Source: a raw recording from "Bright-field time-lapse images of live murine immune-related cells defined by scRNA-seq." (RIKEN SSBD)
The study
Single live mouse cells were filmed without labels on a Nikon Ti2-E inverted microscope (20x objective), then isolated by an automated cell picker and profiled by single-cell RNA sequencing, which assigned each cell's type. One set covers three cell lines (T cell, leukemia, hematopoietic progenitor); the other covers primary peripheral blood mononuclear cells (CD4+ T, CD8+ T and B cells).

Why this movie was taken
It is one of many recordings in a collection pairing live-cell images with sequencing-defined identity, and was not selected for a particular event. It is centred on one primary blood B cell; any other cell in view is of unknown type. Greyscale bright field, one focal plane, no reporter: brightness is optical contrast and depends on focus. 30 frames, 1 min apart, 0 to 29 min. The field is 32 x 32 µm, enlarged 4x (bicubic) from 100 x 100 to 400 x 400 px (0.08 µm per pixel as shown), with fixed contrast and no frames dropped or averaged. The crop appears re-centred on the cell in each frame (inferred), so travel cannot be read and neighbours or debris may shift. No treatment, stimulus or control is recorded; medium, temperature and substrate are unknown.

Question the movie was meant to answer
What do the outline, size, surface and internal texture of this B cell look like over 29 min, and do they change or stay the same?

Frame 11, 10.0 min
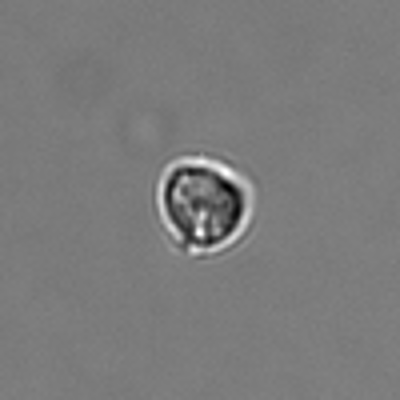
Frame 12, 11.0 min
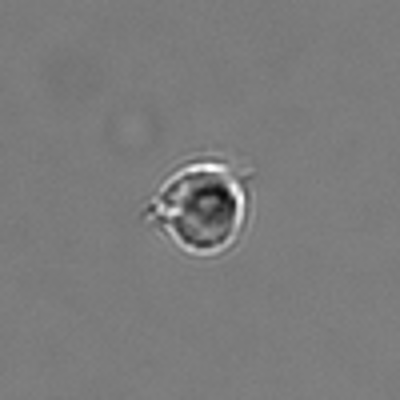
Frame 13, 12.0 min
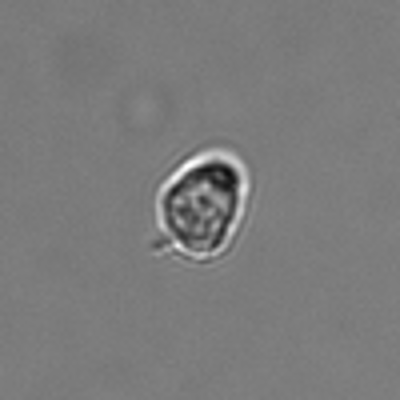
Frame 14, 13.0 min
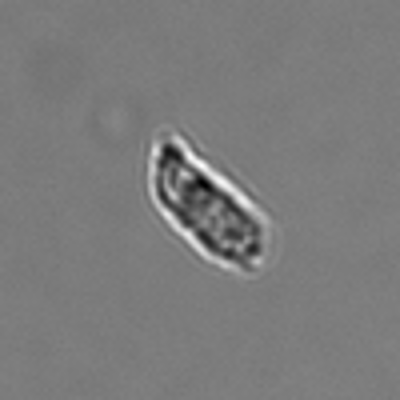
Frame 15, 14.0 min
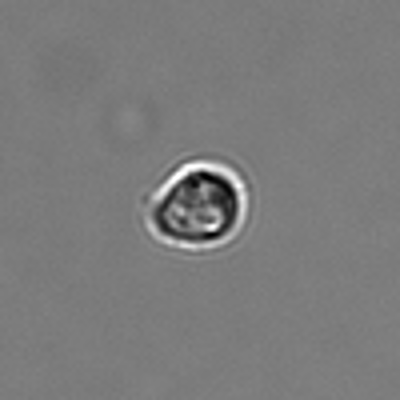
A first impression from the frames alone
The B cell stretches to over twice its width within one minute, then recoils in the next. Between 12 and 13 min the cell goes from about 9 to 13 µm long along its rim, with nearly parallel flanks, and by 14 min it is back to about 8 µm. Its centre moves out about 2.8 µm and back about 1.8 µm. Tipping alone is a poor explanation: at 13 min the cell is narrower (about 5.7 µm) than in its round frames, so the round frames cannot simply be this rod seen end-on. The large nucleus of a resting lymphocyte would probably have to deform too. Failed adhesion, a brief amoeboid stretch or flow past a tether are all possible, and one frame cannot separate them.

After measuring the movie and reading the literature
A blood B cell briefly stretches, then rounds up
In one of 30 one-minute snapshots, a mouse blood B cell is a rod about 13 µm long, roughly 1.5 times its usual length, and a minute later it is round again in nearly the same place; this probably belongs to the ordinary restless shape-changing of lymphocytes, but the cause was not tested.

What could not be tested comes first: no reporter, inhibitor, contact image, volume image or uncropped field exists here, so the cause of this event is inference. No other B cell of three shows the same event.

What is seen is one event, in 1 of 30 frames of one blood B cell. Its length goes from 8.9 to 12.9 to 8.5 µm in successive minutes while its width dips to 6.0 µm. Aspect ratio reaches 2.05 with the halo and 2.50 inside it, against at most 1.38 and 1.49 in any other frame. Noise, background contrast and the absence of repeated frames argue against a focus or splicing artefact. Re-centring the crop and fourfold enlargement cannot make a 4 µm change. The rod is thinner than any other frame of the cell, so a rigid rod seen end-on is a poor explanation, although tilt in a single focal plane may contribute.

The cell returned near where it had been: its edges along the rod direction were within about 0.2 µm of their earlier positions, with a net centroid shift of about 1 µm. But its long axis turned by about 70 degrees or more at each step, and the rod lay along what had been its short axis. So this was not simply the 12 min shape pulled longer, and the same two ends cannot be followed. 'Stretches and then recoils' is fair as a description of length, but elastic recoil cannot be told from active retraction.

One of five other movies repeats it. A CD8+ T cell goes from 7.7 to 11.1 to 8.0 µm over three consecutive frames, and from 9.8 to 11.5 to 8.0 later, the second peak being less robust to threshold. Three other B cells and a CD4+ T cell show no such peak; one B cell becomes two-lobed and rounds up, with aspect ratio only 1.37.

The best reading is ordinary amoeboid shape change by a weakly attached lymphocyte, caught in one phase by sampling each minute. The nearest paper opened, on chronic lymphocytic leukaemia, describes B lymphocytes passing between round and irregular or elongated forms within about 20 s. It also cuts the other way: normal B cells did not show major shape change, and leukaemic ones did not at low density. Lymphoma cells that oscillate on the spot are a second parallel. What is left as new is one healthy mouse B cell doing this once, in unknown medium on an unknown surface. The record does not mention it, and no source paper was found.

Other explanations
1. Failed one-sided adhesion or step: about 12%, a variant of the same motility. For: one edge moved about twice as far. Against: the opposite edge also moved outward. If the marks are on the optics and the stage shifted about 2 µm, one fixed end is possible; and since the long axis turned, edge movement does not identify material ends.
2. Flow stretching a tethered cell: about 8%; cannot be tested without the uncropped field. Against: return to place; the axis turns between frames; similar stretches in another movie. The marks staying put is not evidence against flow, as they may be fixed to dish or optics.
3. Tipping of a permanent rod: about 2%. Against: end-on it would be about 4.5 µm wide inside the halo, while the narrowest other frame is 5.1 µm. A single focal plane cannot rule out that tilt contributes to length.
4. Focus, splice, wrong cell or segmentation: about 3%. Against: blob contrast, noise, four thresholds; one object in every frame. The crop itself cannot change length.
5. Division or death: under 1%; a single intact cell persists for 15 min afterwards.

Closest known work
Nearest: PMC3995717 (opened). CLL B lymphocytes in culture switch between circular and irregular or elongated shapes in under 20 s (Fig. 4A caption: round to elongated within 21 s) during amoeboid random walk. Same: B-lineage cell, no added chemokine, fast reversible change. Differs: human leukaemic, dense culture (no change at low density); it says normal B cells in comparable mononuclear-cell cultures showed no major shape change. Left as new: one healthy mouse B cell, alone in its crop, reaching AR about 2 in one frame.
PMC9763939 (opened): B-leukaemia and lymphoma lines under agarose, including non-migratory MINO cells that oscillate on the spot through continuous protrusions. Same: shape activity without net travel. Differs: malignant lines, confinement.
PMC9627044 (opened by keyword): naive B-cell migration to CXCL13; the passages read say nothing on one-minute elongation and rounding.
PMC3212573 (not opened, abstract only): amoeboid cells use one pseudopod cycle for walking, gliding and swimming; not lymphocytes.
PMC5747518 (not opened, abstract only): pauses in basal T-cell motility; T cells only.

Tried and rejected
A first debris-tracking script returned no output and was replaced. In frames 11 and 14 the ring mark overlaps the cell halo (correlation 0.81, 0.85), so positions were re-measured from the second mark; the ring-based values and overlay in a check are superseded. The second mark is lost or poorly matched from frame 23 on. My earlier draft read the edge positions as the same two ends moving out and back, and counted weaker elongations in two other B cells as repeats; the turning axis and the peak test do not support either, and both are withdrawn. For the record, those weaker cases are plate1_13 (necked at frame 13, AR 1.37, round by frame 15) and plate2_15 (AR up to 1.30 at threshold 12, 1.48 at threshold 20). Plate1_17 (1.18 or 1.41) and plate8_86 (1.27 or 1.39) also depend on threshold. CD8+ frames from 20 on were excluded because a second cell overlaps; a faint second outline already shows at 18-19. That movie has inverted contrast, so absolute sizes are not comparable. Some threshold-30 widths (frames 17, 25) are broken outlines.

